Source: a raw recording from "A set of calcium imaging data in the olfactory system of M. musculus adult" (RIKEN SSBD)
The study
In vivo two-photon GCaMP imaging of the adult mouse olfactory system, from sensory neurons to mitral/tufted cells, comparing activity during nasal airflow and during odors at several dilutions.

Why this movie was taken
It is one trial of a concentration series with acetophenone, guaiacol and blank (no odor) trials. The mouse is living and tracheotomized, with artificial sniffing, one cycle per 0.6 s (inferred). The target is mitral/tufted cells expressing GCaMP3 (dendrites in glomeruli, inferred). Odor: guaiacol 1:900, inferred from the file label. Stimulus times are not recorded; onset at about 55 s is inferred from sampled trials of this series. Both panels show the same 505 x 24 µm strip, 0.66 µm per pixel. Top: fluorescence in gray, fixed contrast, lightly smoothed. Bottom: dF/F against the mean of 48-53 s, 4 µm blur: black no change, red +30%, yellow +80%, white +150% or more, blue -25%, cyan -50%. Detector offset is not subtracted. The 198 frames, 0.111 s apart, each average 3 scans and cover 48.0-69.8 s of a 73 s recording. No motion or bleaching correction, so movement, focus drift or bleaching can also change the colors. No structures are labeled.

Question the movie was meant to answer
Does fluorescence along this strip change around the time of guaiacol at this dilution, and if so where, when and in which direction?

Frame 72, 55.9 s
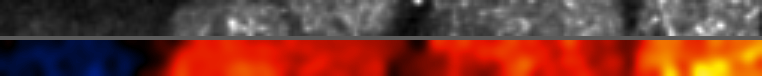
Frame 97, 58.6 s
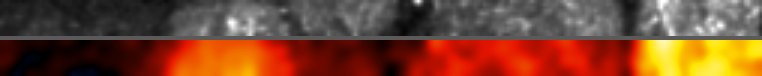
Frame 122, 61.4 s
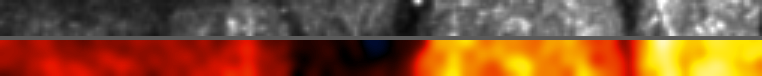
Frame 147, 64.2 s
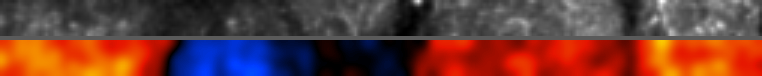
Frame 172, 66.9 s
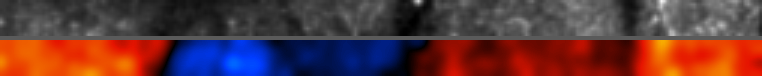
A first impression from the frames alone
The domain between the gaps fires an offset surge just as the other excited domains collapse. Frames: this domain peaks near +55% at 56.6 s and sags to pulses of about +36%. At 61.4 s it surges to about +60%, its highest level, in nearly the same bright-spot pattern as at 56.6 s. In the same sniff the far right pulse shrinks and the farther left domain misses its pulse and heads below baseline. If odor is falling then, this tissue responds most to changing or intermediate concentration, at both onset and offset. Inference: falling odor may release these tufts from inhibition, from depolarization block, or from receptor-axon spike failure at higher drive. A real off-response is another option. The notes give this one line and do not link it to the onset overshoot.

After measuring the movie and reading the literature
One bulb domain surges as odor fades
In one guaiacol trial in one mouse, a patch of smell-processing tissue that had settled to weaker sniff-by-sniff pulses gave one large pulse when the odor seemed to start fading and its responding neighbors weakened; smell-relay clusters that respond at both odor onset and offset are already on record.

What could not be tested comes first. There is no odor, flow or valve trace, no second guaiacol 1:900 trial and no view of the sensory input. The surge is absent in guaiacol 1:100 and not distinct in acetophenone 1:300.

With each artificial sniff, calcium in mitral/tufted dendrites rises and falls every 0.6 s. Guaiacol 1:900 excites several domains. The one between the dark gaps overshoots at first and then declines, its estimated drive falling from 413 to about 235. At 61.2-61.4 s one pulse returns to 420 and fluorescence reaches its highest level of the trial, 106% against 97% at onset. All 27 sub-blocks take part. Frame sampling would change a rise by about 3 points, not 30; registration leaves the pulse intact; neither gap shares it. The event is real, and it is one event.

Two details change. The match to the onset bright spots is no better than the plateau's. And the left domain still fires in this sniff, at 89% of its previous drive, and misses the next; the far right and middle-left domains drop 22-25%, while the far-left region does not drop. The surge belongs to a weakened odor sniff. That odor was falling is inferred.

A surge above all six previous sniffs occurs in 2 of 4 odor trials, this one and acetophenone 1:2700 (209 against 83-149), and in 0 of 1 blank. The acetophenone case is less secure: jumps of similar size occur without a stimulus in other regions, and its sniff came early. Guaiacol 1:100 gives larger, growing pulses and no surge. That speaks against depolarization block, spike failure or a simple preference for intermediate concentration. Release from the left domain alone fits poorly: the surge begins before that domain collapses, and in both acetophenone trials the left domain is silent while the middle one stays modest. A puff at valve closure should enlarge the neighbors too, and they shrink, but without a trace it stays open.

My commitment, about 55%: a history-dependent ON+OFF response, in which adaptation or inhibition holds the pulse down and lifts slightly before excitation is lost. The cause is untested.

The kind of event is known. The nearest paper opened, PMC8474650, found combined on and off responses in 28 of 500 mitral/tufted glomerular measurements. Spikes also depend on sniff-to-sniff concentration change, though nearly all such responses fall when concentration falls. What may remain new is the timing, in a sniff when excited neighbors still fire. It rests on one clear trial in one mouse, and the source paper could not be read.

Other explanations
1. Depolarization block or receptor-axon spike failure at 1:900: about 7%. For: enhancement at onset and offset. Against: guaiacol 1:100 gives larger, growing MID pulses (375 to 566), no sag, no surge, opposite to the first reader's prediction. Untested directly.
2. Static preference for intermediate concentration: about 8%. Against: 1:100 drives more than 1:900. A different network state at 1:100 could rescue it.
3. Brief odor or flow change when the valve closes: about 18%. For: MID grows with concentration; the early sniff in acetophenone 1:2700; MID dips at about 55.5 s in the blank, suggesting a flow effect; no stimulus trace. Against: ML and FR, also larger at 1:100, fall in the surge sniff; 0 of 1 blank surges.
4. Release from inhibition by L alone: about 5%. For: in guaiacol 1:100 MID grows as L fades. Against: timing; in 2 of 2 acetophenone trials L is silenced while MID stays small.
5. Chance, movement, sampling or scaling: about 7%. For: single trials, and chance jumps of z 3.6-4.3 exist. Against, for guaiacol 1:900: registration, sampling simulation, 27 of 27 sub-blocks. The acetophenone repeat is less secure.

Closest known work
Nearest: PMC8474650 (opened): two-photon mitral/tufted glomerular output; 28 of 500 glomerular measurements showed both an on and an off response, 2 of 500 off only, not seen in sensory input. Same: odor-excited M/T glomeruli with an added off component. Differs: the passages read do not compare single artificial sniffs with neighbors. Left as possibly new: the surge falls in a sniff in which three excited neighbors still fire but weaken; 1 event.
PMC6397952 (opened): M/T spikes depend on sniff-to-sniff concentration change; 41% of responsive cell-odor pairs. Differs: 46 of 49 increase for increments and decrease for decrements, opposite to this surge.
PMC3578271 (opened): juxtaglomerular cells; OFF in 3% of responding cells and 2% of responding glomerular regions.
PMC8059884 (opened): glutamate input dynamics; passages show adapting, facilitating and suppressed forms, not an offset surge.
PMC8127944 (opened): plume tracking; its correlation and mean-response analyses exclude onset and offset.
PMC11908152 (opened, a check, search words found only its title): abstract on non-monotonic M/T glomeruli.
PMC6597857 (opened, a check, no match): abstract only, artificial inhalation dynamics.
PMC12236928: abstract only, not opened.

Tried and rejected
- Movement: drift up to 0.3 display px in the main movie; in acetophenone 1:2700 a steady 1.2-1.4 px around the surge, and the drive stays 202 after registration.
- Frame averaging (3 scans, 5.4 frames per sniff): simulated, too small.
- Additive display offset: rescales all percentages together, so cannot reorder peaks (reasoning).
- Calcium accumulation as the whole story: derivative-based drive still surges for decays of 0.3-0.8 s.
- Fixed-window rises in acetophenone trials missed troughs (z 1.8 and 0.6); drive peaks used instead.
- Sniff-phase shift: lag behind L 0.18 s against 0.20-0.24 s, below one frame; not claimed.
- 'Same bright-spot pattern as onset': equally true of the plateau.
- Single sub-region origin: all 27 blocks surge.

